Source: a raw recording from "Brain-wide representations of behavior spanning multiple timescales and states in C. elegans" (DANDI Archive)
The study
The authors record calcium in neurons across the head of freely crawling adult C. elegans while measuring locomotion and feeding, to ask how neurons represent behaviour, over which timescales, and how this depends on the animal's state. Some animals received a heat pulse; this one did not.

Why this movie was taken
One of many recordings in the collection, not chosen for what it shows; it may be uneventful. Young adult, NeuroPAL strain SWF702, spontaneous behaviour. A stage tracks the head under a spinning-disk confocal. Spots are neuronal nuclei, not identified here. Left: GCaMP (brighter with calcium) as recorded, turning with the head. Top right: GCaMP centred and rotated to hold the head roughly still. Bottom right: calcium-insensitive red nuclear markers, aligned alike; changes shared by both right panels are motion or focus. Maximum depth projection, lightly smoothed, fixed contrast; fast movement smears nuclei; orientation may be rotated or mirrored. 100 frames, about 0.6 s apart, 0 to 59.55 s; 0.36 µm per pixel. Separately scored reversals (backward crawling, may be off by 0.6 s): 0.0-6.6, 15.1-22.2, 28.9-42.7, 46.9-48.1, 52.3-58.4 s. Feeding pumps almost absent.

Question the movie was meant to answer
Does GCaMP brightness of any nuclei change independently of the red channel, and does any change relate in time to crawling direction?

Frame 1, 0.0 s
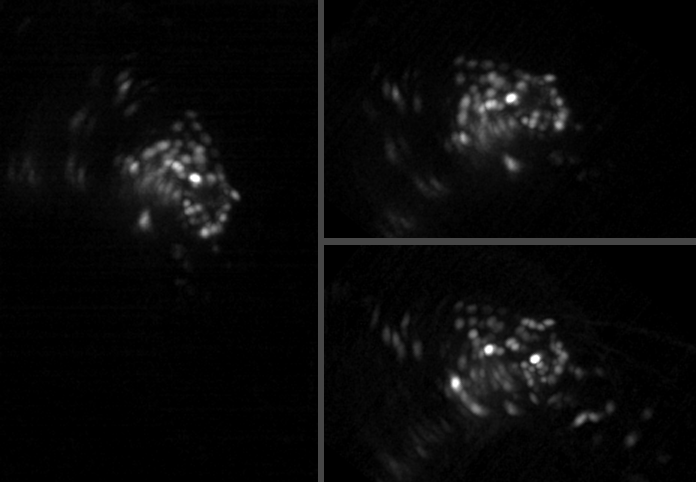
The neurons filmed here sit in the head ganglia of an adult *C. elegans*, crowded around the pharynx and nerve ring, where their processes meet, integrate sensory input and direct movement. Each spot is a neuronal nucleus. Calcium entering an active neuron raises its nuclear GCaMP signal, usually over seconds, while the red markers show where nuclei are regardless of activity. From other work, command neurons such as AVA and AVE, with AIB and RIM, are active during reversals, while AVB, RIB and others favour forward crawling; the recording asks whether such opposing activity follows this worm's direction changes. No nucleus is identified here, so those names remain context.

The worm is scored as reversing at this moment, with almost no feeding. One nucleus within the main ganglionic cluster has by far the strongest GCaMP, yet its aligned position in the red channel is not among the brightest, so marker abundance alone does not explain it. It could belong to a reversal-active neuron, but high indicator expression or resting calcium would look the same in one frame. Most neighbours show moderate GCaMP. Several outlying nuclei are stretched in both channels, probably by head movement, so their brightness is less trustworthy. The transition near 6.6 s offers the first test.

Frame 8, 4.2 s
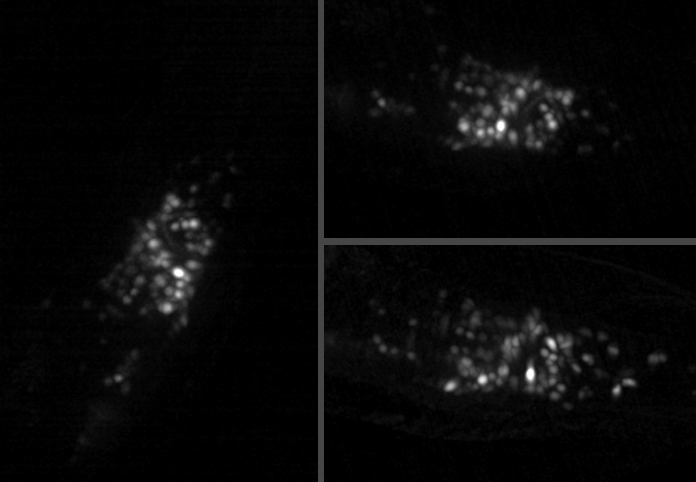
The reversal continues while the head swings out of a deep bend. At first the ganglia lie on a curve, with tissue on both sides angled toward the same flank. By about 2.4 s head and neck are much straighter, and the cluster stays elongated to 4.2 s. Head and neck muscles probably relaxed on the inside of the bend and shortened opposite; in other work, reversal waves travel from tail to head, which could carry this curvature out through the nose.

An isolated nucleus just outside the ganglia, on the side toward which the head was first bent, is a calcium candidate. Its red signal falls by about half from 0 to 3.6 s as the tissue moves, but its GCaMP falls only by about a quarter, so its GCaMP-to-red ratio climbs from about 1.2 to 1.7 during the reversal. What appears to be the same neuron in the main cluster remains the brightest in GCaMP, although its red counterpart is only moderate. Its signal sits at the top of the displayed range, which would hide a modest rise or fall, so activity, high expression and resting calcium remain equally possible. Its shift toward one edge of the ganglia comes with rearrangement of the red nuclei, so it reflects bending or rolling tissue. The smear near 1.2 s affects both channels.

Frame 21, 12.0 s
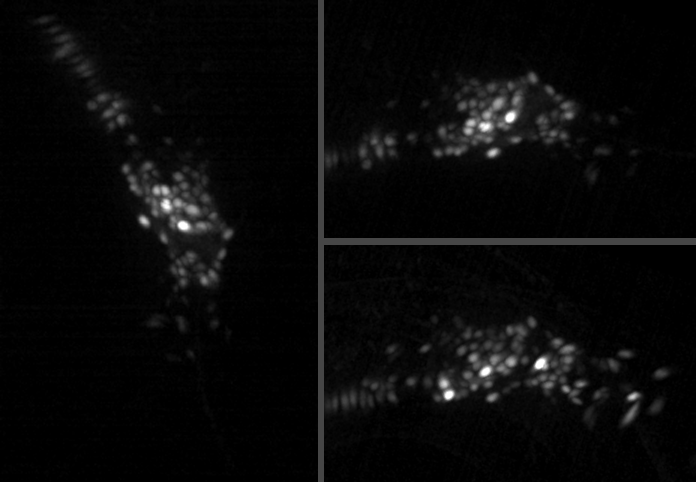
The worm ends its reversal and swings its head into a sharp turn, coming out pointed almost the opposite way. At 6.6 s the anterior nuclei are bent and streaked in both channels; by 8.4 s the ventral-cord side of the ganglia, which had trailed one way, lies on the other. Neck muscles probably contracted strongly along one flank. In other work, sharp turns typically follow a reversal and neurons including RIV are active during them (PMC8570696), before forward crawling resumes.

The isolated nucleus at the ventral edge changes its calcium around this transition, but not in the way its brightness first suggests. From 6.6 to 8.4 s its GCaMP nearly doubles and it becomes one of the brightest, yet its red counterpart doubles too, so the jump is mostly the nucleus coming into clearer view. Its GCaMP-to-red ratio is highest at the end of the reversal, about 1.8 at 4.8 to 6.6 s, then falls to 1.6 at 8.4 s, 1.2 at 10.8 s and 1.0 at 12.0 s. A rise during backward crawling and a fall once forward crawling resumes fit a reversal-related neuron better than a forward one, though this is a single cycle. A very bright central nucleus persists into forward crawling, but its signal is at the display ceiling and the turn makes the match uncertain.

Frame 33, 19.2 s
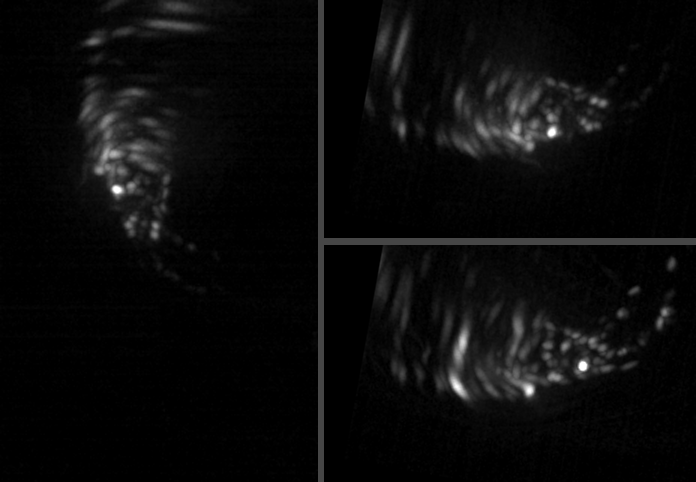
The worm crawls forward briefly, then starts another reversal near 15.1 s, its neck bending one way and then the other. At 16.8 s head and neck form an arch concave toward the apparent ventral-cord side; by 19.2 s the nose curves the opposite way, so muscle contraction has probably switched flanks. Neurons behind the nerve ring smear in both channels during this swing.

The isolated nucleus dims between 12.0 and 16.8 s, but its red counterpart loses about 40% as well, so much of the fade is depth or rolling. What remains is still directional: its GCaMP-to-red ratio keeps falling through forward crawling, from 1.0 at 12.0 s to about 0.7 at 15.6 s, and turns upward after the reversal begins, reaching about 1.0 at 18.6 s. That fits a neuron whose calcium builds during backward crawling and drains during forward crawling.

The bright central neuron near the nerve ring stays bright through forward crawling, dips around 15.6 s with its red counterpart, and stands out again at 16.8 and 19.2 s, away from the strongest red nuclei. Its persistence argues against simple reversal-only activity, although the display ceiling could hide changes. Several neighbours behind it look brighter at 14.4 than 16.8 s, possibly forward-related, but overlapping nuclei leave this uncertain.

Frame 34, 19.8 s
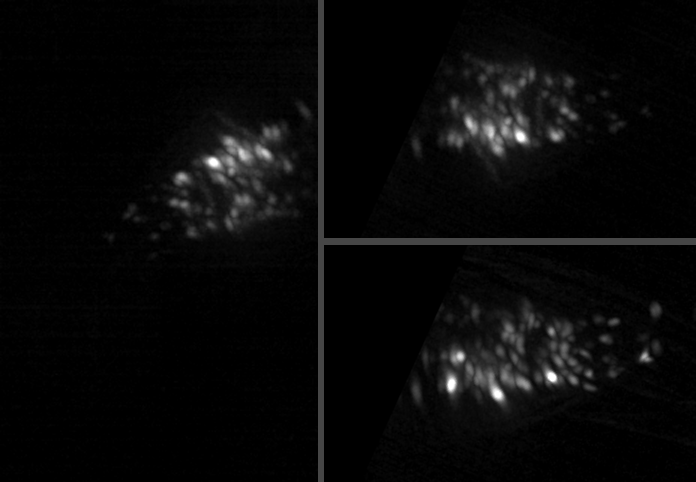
The worm makes a very fast head swing partway through the scored reversal: within one 0.6 s step the ganglia rotate by close to a right angle, and the curved nose comes back nearly in line with them. Neck and head muscles on the previously bent flank probably relaxed while the opposite flank shortened; backward travel around a body bend could add to the rotation.

The brightest GCaMP neuron survives this swing with little change. It keeps the same distance behind the strongest red nucleus at both times, so it is very probably the same cell, which strengthens the case for sustained signal within this reversal. Neurons behind the nerve ring sharpen into several bright GCaMP spots, but the red nuclei sharpen too, so this reflects slower movement rather than a shared calcium rise. The nucleus at the strongest red position also looks somewhat brighter in GCaMP, but one blurred-to-sharp comparison cannot establish activity. Cells farther back have left the field.

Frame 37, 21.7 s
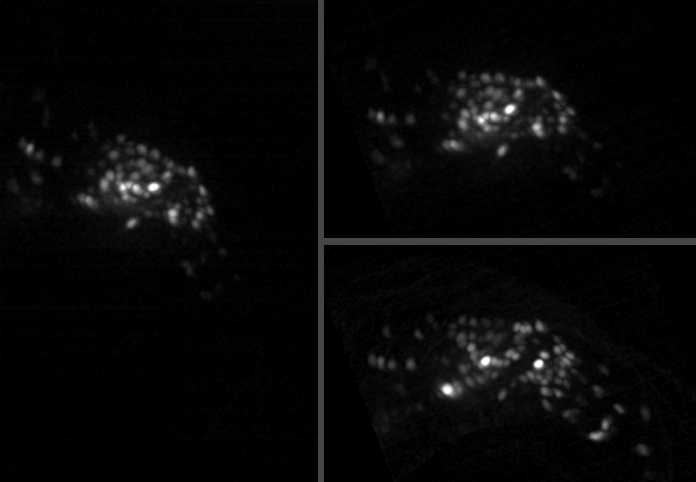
The worm folds its head and neck into a deep bend as the reversal nears its end, much like the turn after the first reversal. The ganglia are nearly straight at 19.8 s and sharply arched by 20.5 s. They keep that arch while the whole head swings round by roughly 135° up to 21.7 s. Muscles on the concave flank probably stay contracted, reorienting the worm before it crawls forward.

An isolated nucleus on the concave edge, probably the same one as before, is among the brightest in GCaMP at 20.5 s and then dims by 21.7 s. Its red counterpart dims by almost the same fraction, so that fade is mostly depth or motion, not falling calcium. Its GCaMP-to-red ratio stays near 1.4 throughout, about twice its level at the start of this reversal. High calcium late in backward crawling matches its behaviour in the first reversal.

The brightest central neuron keeps its spacing from the strong red nucleus ahead of it and stays bright, consistent with sustained signal through the bend.

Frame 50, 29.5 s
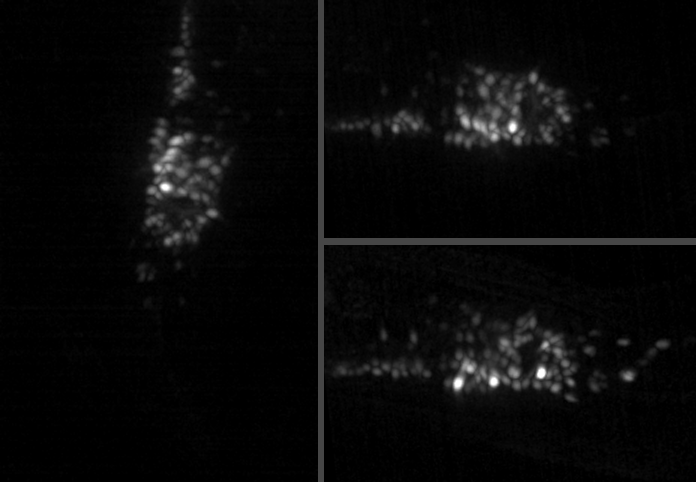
The worm leaves its turn and crawls forward from about 22.2 s, then starts reversing near 28.9 s. The deep fold opens by 22.9 s, and milder bends toward the ventral-cord side return at 25.3 and 27.1 s, as expected if head and neck muscles contract alternately to steer. By 29.5 s the ganglia are shorter and deeper and the nose tilts the other way; the red nuclei rearrange too, so the tissue has probably compressed or rolled.

The isolated nucleus loses calcium steadily through this forward run. Its raw GCaMP swings widely, bright at 22.3 to 22.9 s, less than half as bright at 24.1 s and brighter again at 25.3 to 26.5 s, but red makes the same swings, so these are depth or rolling with the head bends. Beneath them the GCaMP-to-red ratio falls smoothly from about 1.4 at 22.3 s to 1.15 at 24.1 s, 1.0 at 25.3 s and 0.9 at 27.1 to 28.3 s. This repeats the decline of the first forward run and ties the signal to crawling direction, not to individual bends.

The brightest central neuron stays bright through forward crawling and into the reversal, further weakening a reversal-only interpretation. At 29.5 s neurons behind it crowd together in both channels, so no reversal-onset calcium rise is clear there.

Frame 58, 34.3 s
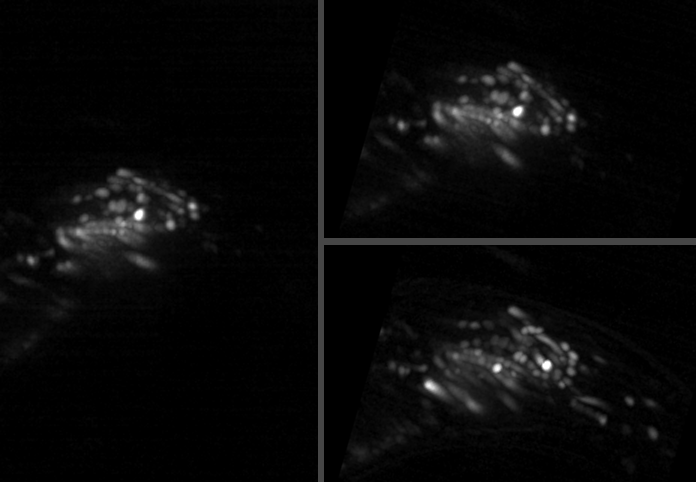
The worm keeps crawling backward, and its head swings from flank to flank as it goes. Head and neck bend toward the apparent ventral-cord side at 30.1 s, the opposite way at 31.9 s, and back by 33.7 to 34.3 s, one cycle in roughly 4 s. Muscles on the two flanks are probably contracting in turn as the reversal wave passes forward through the neck.

The brightest GCaMP neuron stays brightest through the cycle, keeping its place between two strong red nuclei. It lies at the edge of the ganglia in one bend and deeper among its neighbours in the other, and the red nuclei shift likewise, so tissue rolls or shears as muscles pull.

The probable isolated nucleus gains calcium again as the reversal proceeds. Its GCaMP-to-red ratio rises from about 0.9 at 30.1 s to 1.1 at 31.3 s and 1.3 at 33.1 to 33.7 s. Its raw GCaMP is moderate when it stands well apart and flares briefly at 33.1 s, when it lies closer to the ganglia, but red flares too. Where visible, the ratio climbs across both halves of the bending cycle, so backward crawling explains it better than bend direction. At 34.3 s it is streaked by motion in both channels.

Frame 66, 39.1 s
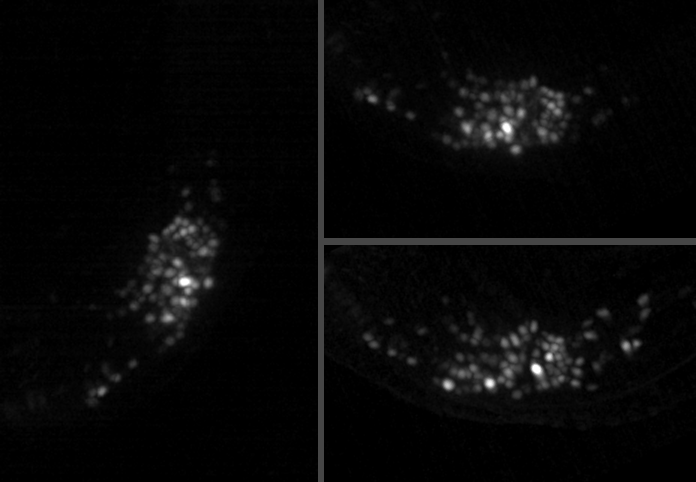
The worm keeps crawling backward, but more slowly, and its head now bends more slowly too: mean backward speed drops from about 0.15 mm/s at 30-33 s to 0.04 mm/s at 36-39 s. Head and neck hold their bend toward the apparent ventral-cord side until about 36.1 s, swing through nearly straight by 37.3 s, and are curved the opposite way by 38.5 to 39.1 s. Moving from one side to the other took about 2 s in the previous cycle and takes roughly 4 to 5 s here, so the muscles of the two flanks are probably alternating more slowly as the reversal itself slows.

The isolated nucleus keeps gaining calcium late in this reversal. Its raw GCaMP changes little overall, but its red counterpart dims as the nucleus moves from well apart to close against the ganglia, so its GCaMP-to-red ratio rises from about 1.4 at 34.9 to 36.7 s to 1.8 at 39.1 s. It does so while backward speed falls, so it follows time spent reversing more than speed, and it has now risen under both bend directions.

The brightest GCaMP neuron stays bright through this change and keeps its place between the same two strong red nuclei. Neurons behind the nerve ring show no clear calcium change; their streaking at 36.7 s occurs in both channels.

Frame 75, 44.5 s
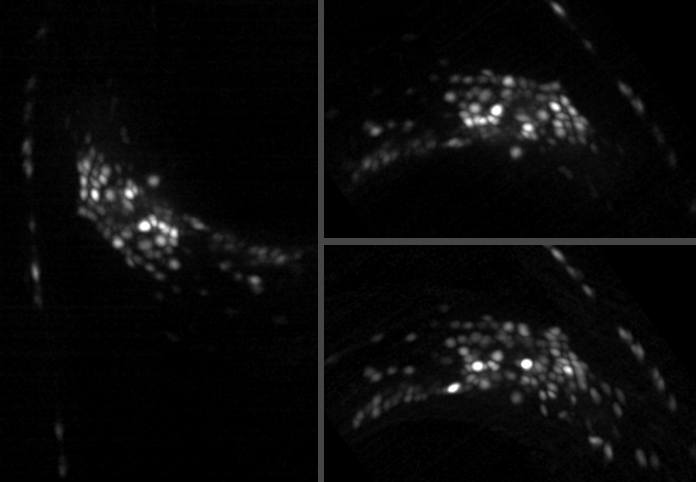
The worm ends its long reversal in a deep turn, its head sweeping through most of a circle. Head and neck are still curved away from the apparent ventral-cord side at 40.9 s, begin folding toward it by 42.1 s, and stay strongly arched to 44.5 s. A row of nuclei then crosses ahead of the nose in both channels, probably the worm's own ventral cord, as expected if sustained contraction of one flank curls the head back toward the body in an omega-like turn.

The probable isolated nucleus looks brightest at 42.1 to 43.3 s, but its GCaMP and red both roughly double from 39.1 s, so the flare is mainly a clearer view of it. Its GCaMP-to-red ratio is already high before the turn and stays at 1.6 to 1.7 to 43.3 s, then drops to 1.2 by 44.5 s while the fold persists. The fall therefore follows the end of backward crawling, not the end of the bend.

Several neurons at the front of the ganglia brighten in GCaMP at 43.9 to 44.5 s, to well over one and a half times their previous level, while red at the same places stays level. This is a candidate calcium rise just after the reversal ends. The brightest central neuron stays bright between the same two strong red nuclei.

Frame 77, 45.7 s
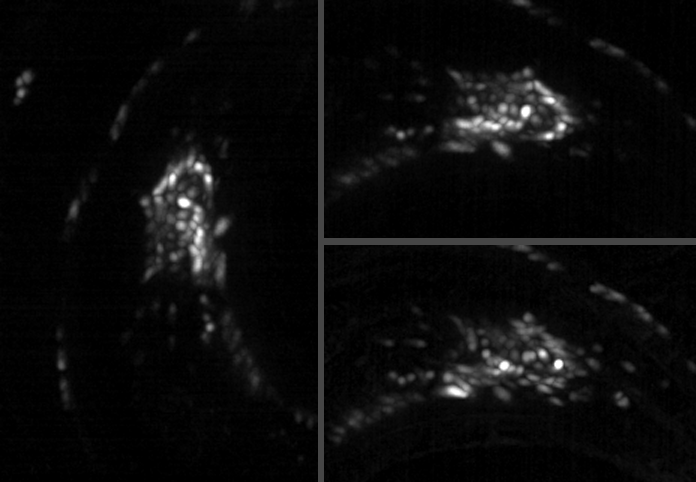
The worm is still curled in its post-reversal turn and turns its head through roughly another 50° in 1.2 s. Some nuclei are sharp while others streak in both channels at 45.1 s, because different depths are scanned at different moments; the ganglia's apparent lengthening then is motion, not stretch. By 45.7 s the nose nuclei bend less steeply toward the concave side, and the probable ventral cord, which had run nearly straight across the nose, arcs around the head. The concave muscles have probably begun to relax, letting the head slide along the inside of its own body as the turn opens.

The isolated nucleus keeps a low GCaMP-to-red ratio of about 1.2, so its calcium has not recovered since the reversal ended. The brightest central neuron again keeps its place between the two strong red nuclei. Neurons along the front edge still look bright, consistent with the calcium rise that began a second or two earlier, although compression and overlap at 45.7 s blur how much of it persists.

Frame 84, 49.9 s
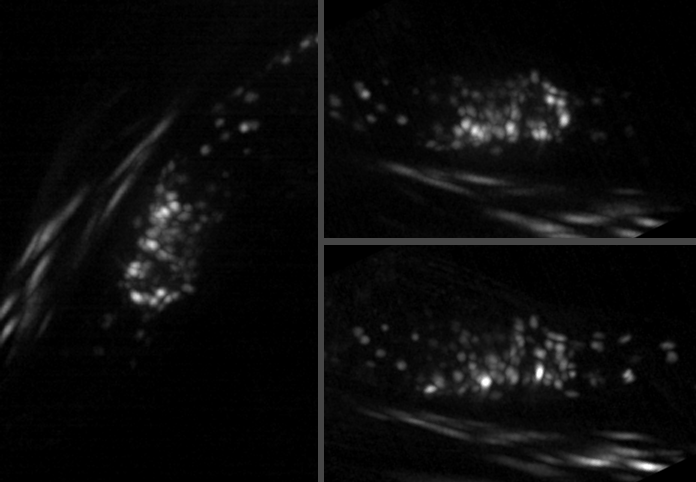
The worm makes the brief scored reversal, then swings its head on through roughly 140° between 46.9 and 49.9 s as it resumes forward crawling. Head and neck bend toward the apparent ventral-cord side at 45.7 s, curve the opposite way by 48.1 to 48.7 s, and are nearly straight at 49.9 s, so contraction has probably switched flanks before relaxing. Another part of the body slides quickly past, smearing in both channels.

The neurons at the front of the ganglia stay brighter in GCaMP than they were before the turn, now at or above the level of red at the same places, and they do so through the brief reversal. Their raised calcium therefore does not simply switch off with 1 s of backward crawling.

The brightest central neuron dominates GCaMP through 46.3 s but loses that lead by 46.9 s and is only moderate near its expected place at 49.9 s. Red at that place falls at least as steeply at 46.9 s, so the sudden drop is mostly depth or overlap; a smaller calcium decrease cannot be excluded. The isolated nucleus shows no clear new peak, though the tissue rearranges too much to follow it securely.

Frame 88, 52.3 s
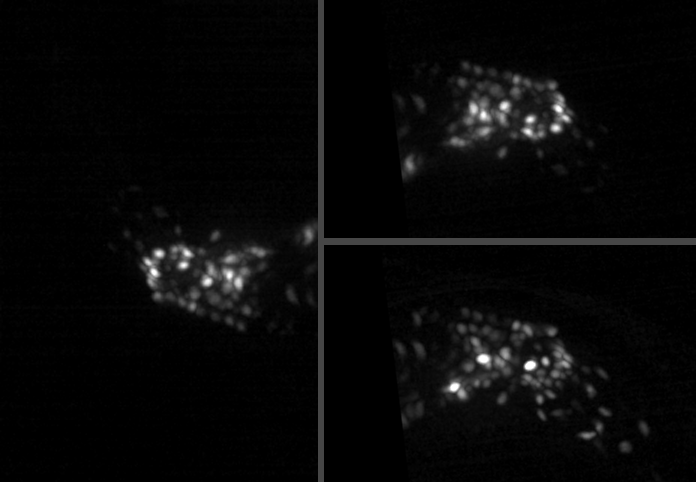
The worm crawls forward by bending its head and neck toward the apparent ventral-cord side, and the head swings through roughly a right angle before the next scored reversal begins at 52.3 s. The nose curves first, by 50.5 s, and the ganglia and tissue behind them arch the same way at 51.1 to 52.3 s. That front-to-back order fits a forward wave, with muscles on the concave flank probably contracting in sequence.

Neurons at the front edge of the ganglia are now among the brightest in GCaMP, about 1.3 to 1.5 times the red signal at the same places and roughly twice their GCaMP level in the earlier forward runs. They probably carry raised calcium through this run, although two earlier runs lacked it, so it is not a fixed feature of forward crawling.

The central neuron still lies between the two strong red nuclei and is clearly bright again from 50.5 s onward, but shares prominence with neighbours and front-edge nuclei. Part of the earlier fall was therefore depth or overlap; the lasting loss of its lead leaves a modest calcium decrease possible.

The probable isolated nucleus is dim at 52.3 s, with a GCaMP-to-red ratio near 0.7, as low as at the end of the first forward run.

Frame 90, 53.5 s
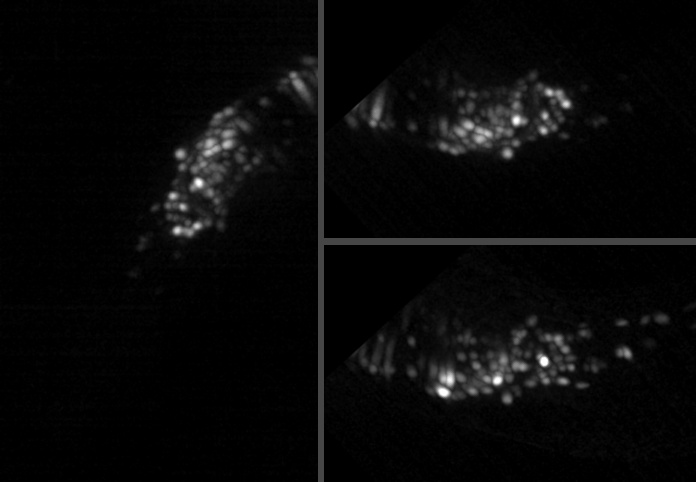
The worm starts the scored reversal by quickly switching the side to which its head bends. The nose still curves toward the apparent ventral-cord side at 52.9 s, while nuclei smear into concentric arcs in both channels as the ganglia pivot; by 53.5 s the nose curves the other way. The previously contracted muscles probably relaxed while the opposite flank shortened. A row of nuclei trailing behind the ganglia at 52.9 s, on the isolated nucleus's side, supports calling that side ventral.

The probable isolated nucleus brightens strongly in GCaMP from 52.3 to 53.5 s. Its red counterpart nearly doubles, so most of this is focus or depth, but the GCaMP-to-red ratio also rises, from about 0.7 to 0.9. A calcium rise beginning with backward crawling, without a deep fold, fits the climbs seen in earlier reversals.

The front-edge neurons lose brightness by 53.5 s while red there stays level, so their raised calcium probably begins to fall as the reversal starts. The central neuron, still between the two strong red nuclei, regains its GCaMP lead as bright neighbours behind it become less prominent. Because the tissue rearranges in both channels, this does not establish reversal-related activation.

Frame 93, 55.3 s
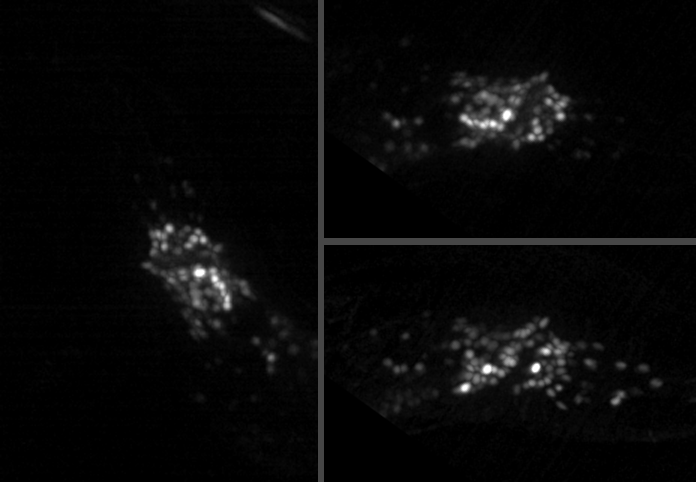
The worm continues its reversal, and its head turns through more than a right angle, fastest up to 54.7 s. Head and neck arch away from the apparent ventral side at 54.1 s. By 55.3 s the ganglia are nearly straight and the nose tips ventrally, so dorsal muscles have probably relaxed as ventral ones shortened. Smearing subsides in both channels, and a nucleus-free band now separates front and rear ganglia, probably the nerve ring, where neuronal processes rather than cell bodies lie.

The front-edge neurons are back to roughly their GCaMP level before the previous turn, while red there is little changed. Their raised calcium has therefore ended within about 3 s of this reversal's start. The central neuron stays brightest in GCaMP, still between the two strong red nuclei. Its regained lead has lasted about 2 s, but the same dominance during forward crawling argues against reversal-specific activity. A row behind it also stands out from 54.7 s, though it sharpens in both channels and includes the position of a strong red nucleus, so no calcium rise is established.

The isolated nucleus no longer stands apart. As its flank became convex it probably tucked against the ganglia, so its ratio cannot be followed here.

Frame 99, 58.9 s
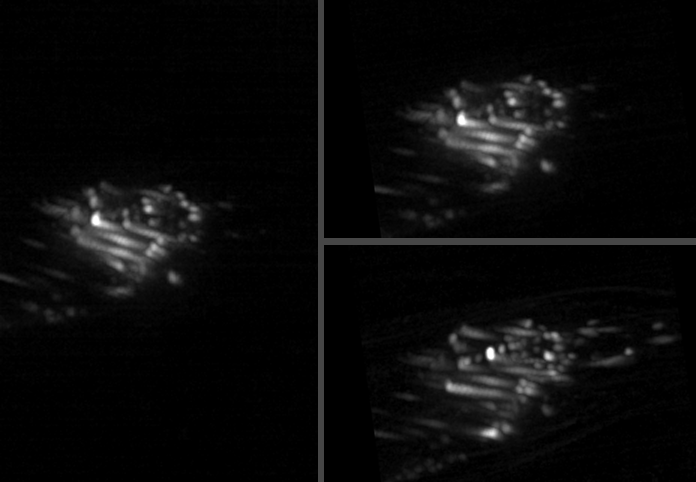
The worm finishes its reversal with another deep ventral turn, swinging its head through more than half a circle by 58.3 s. Head and neck begin folding at 55.9 s, and the ventral cord arcs along the concave side from 56.5 s, so ventral muscles probably contract strongly while dorsal ones lengthen. By 58.9 s, just after the scored reversal ends, the nose nuclei lie nearly straight ahead, as expected if that contraction is relaxing.

The probable isolated nucleus reappears at 55.9 s and becomes one of the brightest at 56.5 to 57.1 s before dimming. Its red counterpart brightens and dims with it, by about 1.7 times on the way up against 2 times for GCaMP, so most of the flare is depth or motion. Its GCaMP-to-red ratio nevertheless continues to climb, from 1.1 at 55.9 s to 1.3 at 56.5 s and nearly 1.4 at 57.7 to 58.3 s, about twice its value as this reversal began. Calcium again builds to the end of backward crawling and does not fall as the raw signal dims.

The central neuron stays brightest through 58.3 s, again without following direction. Streaking in both channels at 58.9 s makes its match there less certain, and the isolated nucleus's fade there says little about calcium.

